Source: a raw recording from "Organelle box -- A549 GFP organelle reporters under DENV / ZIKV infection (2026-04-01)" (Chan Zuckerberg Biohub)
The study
Live human A549 lung adenocarcinoma cells, each well carrying one GFP-tagged organelle marker, were imaged in 3D every 6 h on a spinning-disk confocal, in replicate wells left uninfected or infected with dengue or Zika virus. The collection allows organelles to be compared across these conditions.

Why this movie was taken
It is one field of many, not chosen for what it shows, from dengue well B3. Other movies with this marker cover dengue wells B3 and B4, Zika wells B5 and B6 and uninfected well B2, at the same fixed contrast. Left panel: GFP-TOMM20, marking the mitochondrial outer membrane, a maximum projection that may not span the whole cell depth, shown with gamma 0.7; the brightest parts can saturate. Right panel: label-free phase of the same field, one plane. Only 4 frames, at 0, 6, 12 and 18 h after the first; filming began a few hours after virus was added, dose not given. 0.352 µm per pixel. No channel reports which cells are infected. Cells can move, divide or detach unseen between frames; bleaching, drift and focus are uncorrected. Fields of one well may overlap.

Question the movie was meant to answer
In a dengue-exposed well, do the amount, shape or arrangement of the mitochondrial marker, or the number and appearance of the cells, change over 18 h, and does any change differ from uninfected or Zika-exposed wells?

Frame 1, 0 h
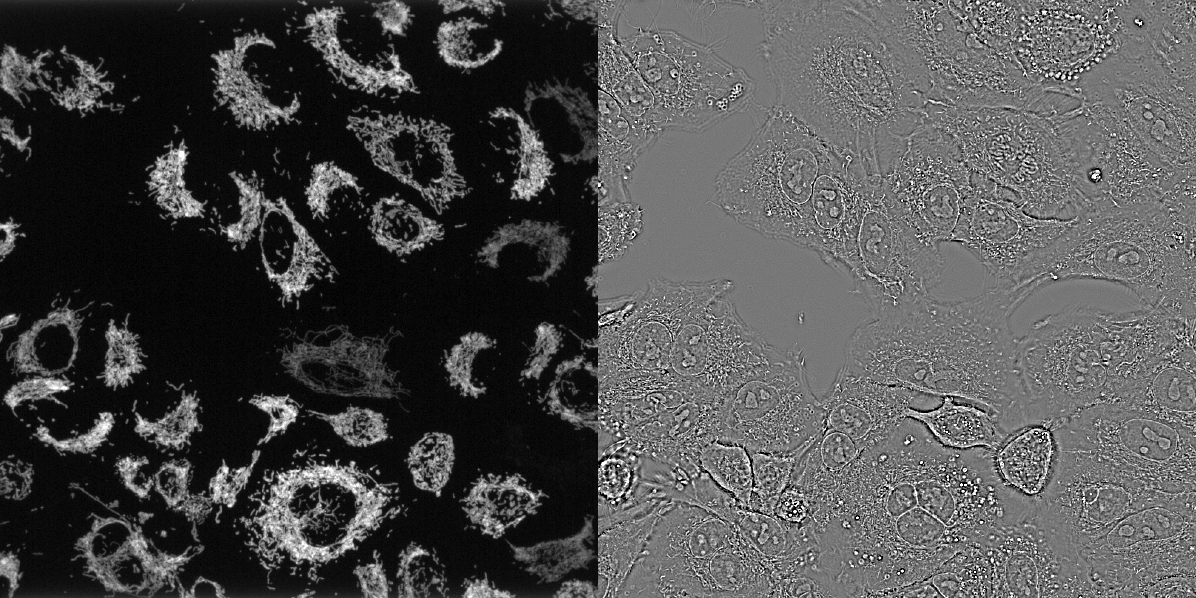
Mitochondria in these A549 epithelial cells form a dynamic population that fuses, divides and travels along microtubules, supplying ATP and helping control cell death. TOMM20 is a receptor of the import complex in their outer membrane, the same membrane that carries the antiviral adaptor MAVS. Dengue replicates on nearby ER membranes. Earlier work disagrees on what follows: one line reports elongation that favours replication [PMC8540793], while in A549 cells themselves the viral protease cleaved mitofusins and impaired fusion, with Drp1 unchanged [PMC4696832]. The movie asks whether either remodelling, or cell loss, develops here.

At this early time, most cells look healthy: they are flat and spread, with clear nuclei and nucleoli in phase, in a patchy monolayer with open gaps. Their mitochondria are mostly short to medium tubules gathered close to the nucleus, often as a crescent on one side, probably around the microtubule-organising centre. The population is cycling: one flat cell has coiled, condensed chromatin without nucleoli, as in prophase, yet keeps tubular mitochondria, and an oval refractile cell with mitochondria scattered through it may be rounding for mitosis. Several cells carry little reporter; the broadest of these has a loose web of long, thin filaments. One very large cell encircles three tightly packed nuclei with mitochondria, and another has a beaded margin around an otherwise intact body. None of this variety identifies infection, so it serves as the baseline.

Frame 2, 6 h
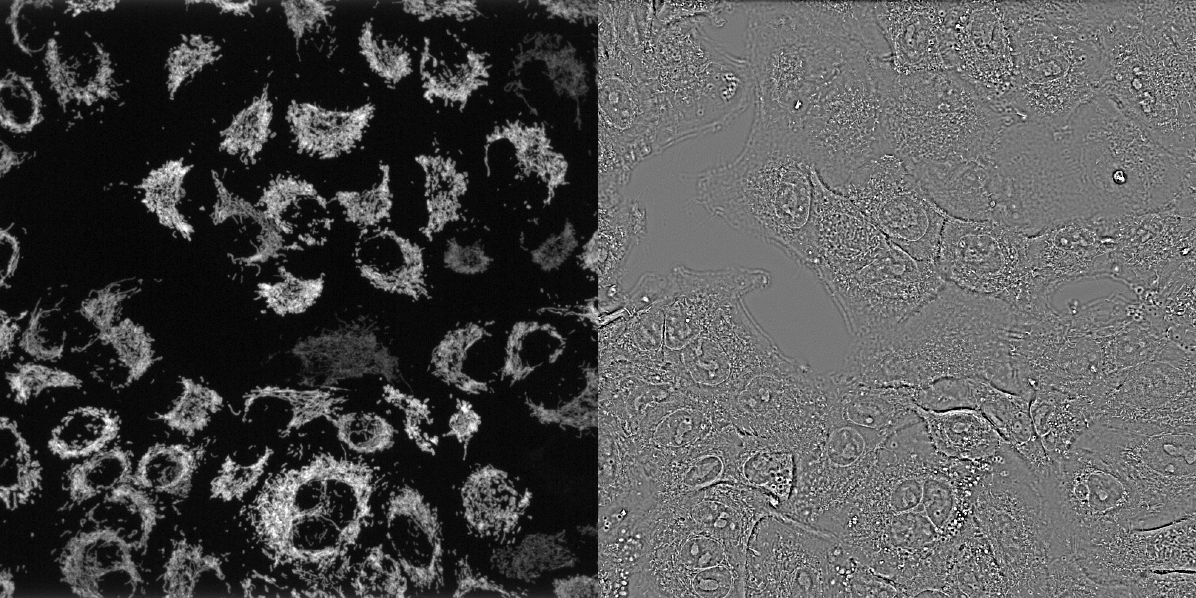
The monolayer stays alive, motile and dividing: cells bordering the largest gap have advanced into it, and open area falls from about 8 to 4 per cent of the field. The flat prophase-like cell and the oval refractile cell seen at 0 h are no longer recognisable; where the oval one lay, two small neighbouring cells with compact mitochondria now sit, probably its daughters, although the division itself fell between frames. Most cells remain spread with clear nuclei, and refractile cells have not multiplied, so there is no sign of net cell loss or a widespread cytopathic effect.

Mitochondria still gather beside or around nuclei, but in several central cells the TOMM20-marked tubules now look stubbier, some almost bead-like: nearly round pieces rise from about a fifth to a third of the separately resolved ones there. That could mean fission is modestly outpacing fusion, from early infection, metabolic or imaging stress, or the cell cycle; a focus difference could also thicken the outlines. Neighbours keep longer tubules, so the shift is uneven and gives no support for widespread elongation. The dim cell's open web has contracted into a denser mat, probably from altered cell shape. The multinucleated cell persists, with mitochondrial strands threading more clearly between its nuclei. Only the uninfected wells can show whether dengue contributes.

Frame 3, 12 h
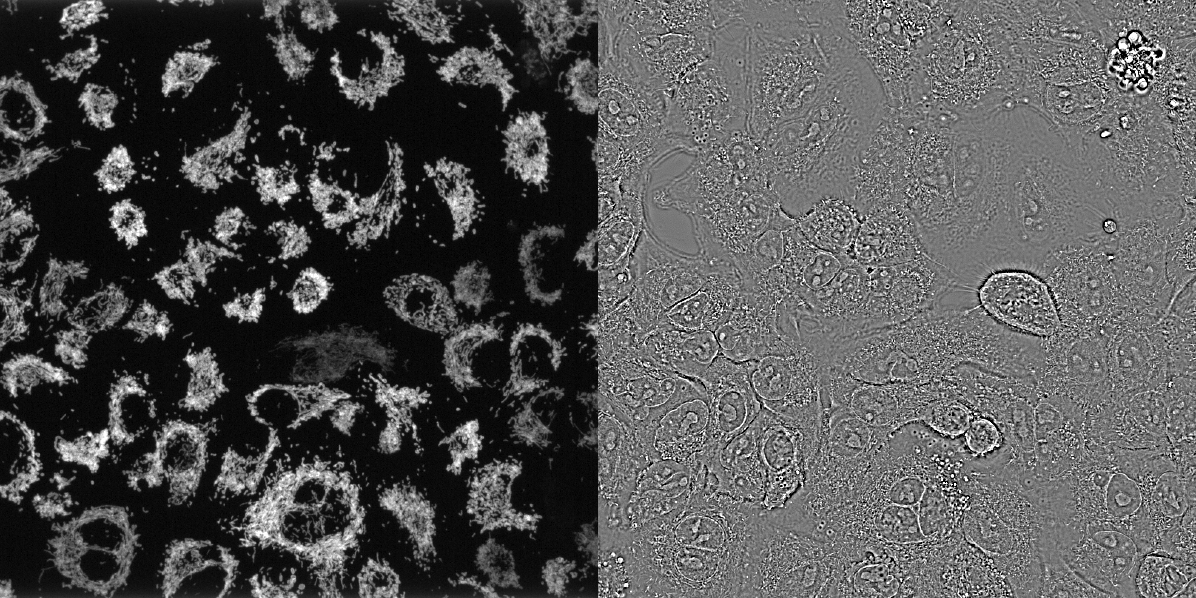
The population is growing and closing the monolayer: the large gap has shrunk to a small pocket, under about 1 per cent of the field, and many smaller, closely packed cells now occupy the centre, each with a compact TOMM20-marked cluster. Divisions between frames probably produced many of them, since migration alone would not explain their small size; a touching pair of small, rounded cells above the multinucleated cell may be recent daughters. An oval cell has drawn in, leaving fine fibres still attached to the substrate, and coarse, clumped material fills the mitochondria-free centre, so it is probably rounding up for mitosis; its mitochondria are still partly tubular.

Short, bead-like mitochondria remain common in these central cells, with isolated pieces farther out, so the change noted at 6 h has persisted there and grown only slightly. Mitochondria fragment around mitosis in other human cells, from G2 onward [PMC3542011], so recent division could contribute as well as infection. Crowding is a weaker explanation for the onset, because much of the shift was already present at 6 h, before these cells were so densely packed. Longer tubules survive in a curved neighbouring cell and in the dim cell's fine mat, which argues against uniform fragmentation.

One strongly blebbed body with very little TOMM20 signal probably marks a dying or dead cell. It is an isolated case, not widespread cytopathic loss.

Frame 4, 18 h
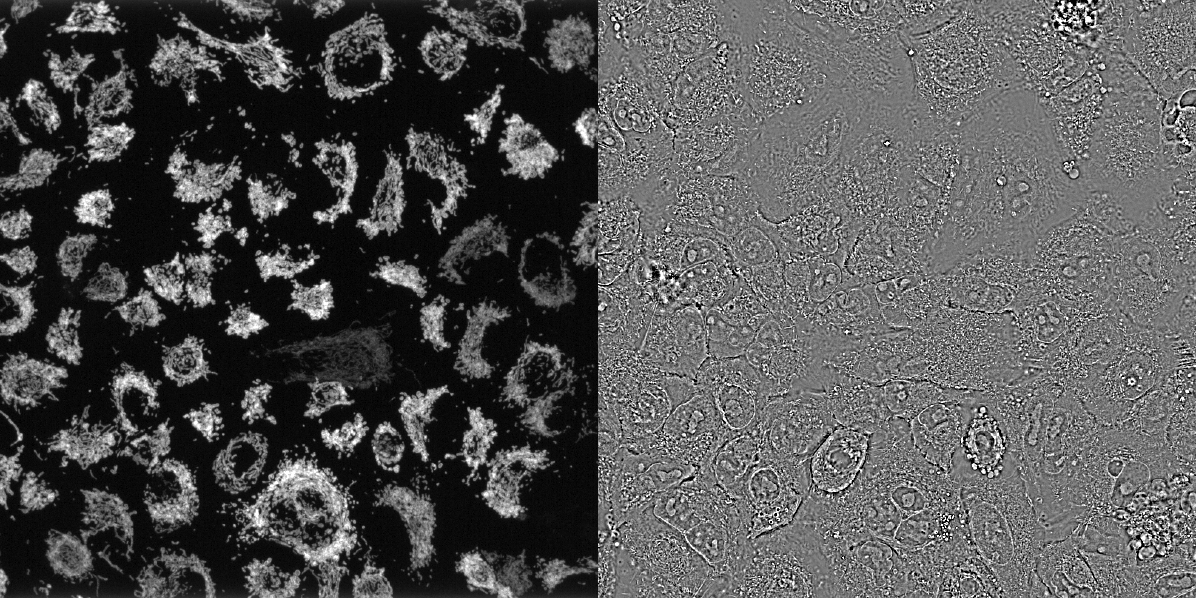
The A549 monolayer has closed its last small pocket, and most cells remain flat with clear nuclei, so proliferation and spreading still outweigh any loss. The oval retracted cell is no longer recognisable; it may have divided, respread or moved. Another oval, refractile cell beside the multinucleated one keeps tubules around a clear centre and may be entering division. Death may be edging up: granular or refractile clumps now lie over or beside cells in at least four places. One of the largest has no detectable TOMM20, as expected of a corpse or debris, and one may be the blebbed body from 12 h, moved. A small cell near the multinucleated one has a beaded, blebby margin yet keeps a ring of mitochondria; since an intact cell had a similar margin at 0 h, this alone does not mark death.

Stubby mitochondria persist in the crowded central cells, while many spread or elongated neighbours keep tubular networks, so mitochondrial form may vary with cell shape, but crowding is not shown to cause it. The dim cell has broadened and its fine filaments separate again, favouring changed cell shape as the reason for its denser mat earlier. The multinucleated cell survives, its mitochondria packed around the nuclei with short pieces outward and the strands between nuclei less distinct.

No field-wide collapse, elongation or TOMM20 loss develops by 18 h. Infection may be sparse or still early; this field alone cannot attribute the local fragmentation.

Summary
A549 mitochondria continually fuse, divide and move along microtubules, and GFP-TOMM20 marks their outer membrane. At 0 h, a patchy monolayer of mostly flat cells carried short to medium tubules, often in a crescent beside the nucleus, and one cell showed prophase-like chromatin. By 6 h, cells had advanced into the largest gap, and some central cells had stubbier mitochondria. By 12 h, the gap was a small pocket, more numerous, smaller cells crowded the centre, each with a compact, often bead-like cluster, and an oval cell was probably rounding for mitosis. Unseen divisions probably supplied many of the new cells, with some immigration possible. One strongly blebbed body suggested death. By 18 h, the pocket had closed, and several refractile clumps suggested a few more deaths. Stubby mitochondria persisted in crowded cells, while many spread or elongated neighbours kept tubules. Growth therefore outweighed visible loss. Cell shape and the cell cycle may influence mitochondrial form; crowding alone does not explain a shift that began at 6 h, and infection could contribute.

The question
Within this field, cell number and packing increase, mainly between 6 and 12 h, as open area falls from about 8 per cent to none; deaths remain isolated. In the centre, nearly round pieces rise from about 19 to 35 per cent of separately resolved mitochondria by 6 h and 40 per cent by 18 h; across the field the rise is only from about 26 to 34 per cent, and long pieces do not become consistently rarer. There is no uniform fragmentation, elongation or collapse. Field-averaged TOMM20 fluorescence rises by about 40 per cent, chiefly because marked mitochondria cover more area; amount per cell was not measured, and projection, saturation, bleaching and focus limit that judgement.

The comparison is partly answered. Two uninfected fields, two other dengue fields and one Zika field also fill in, and compact clusters appear in them. Rounded pieces go from 34 to 37 and 29 to 31 per cent in the uninfected fields, 27 to 34 and 27 to 31 in the dengue fields, and 28 to 35 in the Zika field. The rises tend to be larger in virus-exposed fields, but starting values differ as much as the changes do, and the uninfected fields share one well. No dengue-specific mitochondrial change can be claimed, nor a small one excluded, because infected cells are not identified.

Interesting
1. The multinucleated cell stays nearly in place for 18 h, with mitochondria encircling its three nuclei and strands between them, clear from 0 to 12 h and less distinct at 18 h. It could reflect failed cytokinesis or fusion; its presence at 0 h leaves the origin unknown. Persistence is certain, cause is not. Membrane and DNA labels with faster imaging from before infection could distinguish them.

2. One dim, broad cell also persists, keeping fine, long filaments while crowded neighbours have stubby mitochondria. Spreading may favour extended networks, or high TOMM20 reporter levels may promote clumping. Another dim cell carries short pieces at 6 h, and a bright, broad cell in an uninfected field has long filaments, so reporter level alone seems insufficient. Confidence remains low from so few cells. Micropatterned cells of controlled area, with reporter level and endogenous TOMM20 measured, would separate these.

3. Debris lies over or among intact cells at 18 h, after a blebbed body appeared at 12 h; one large clump lacks TOMM20. Neighbours might be engulfing dead cells, although debris could simply rest on top; confidence is low. Caspase and pH-sensitive corpse labels, with viral antigen staining, would test engulfment and whether dying cells were infected.

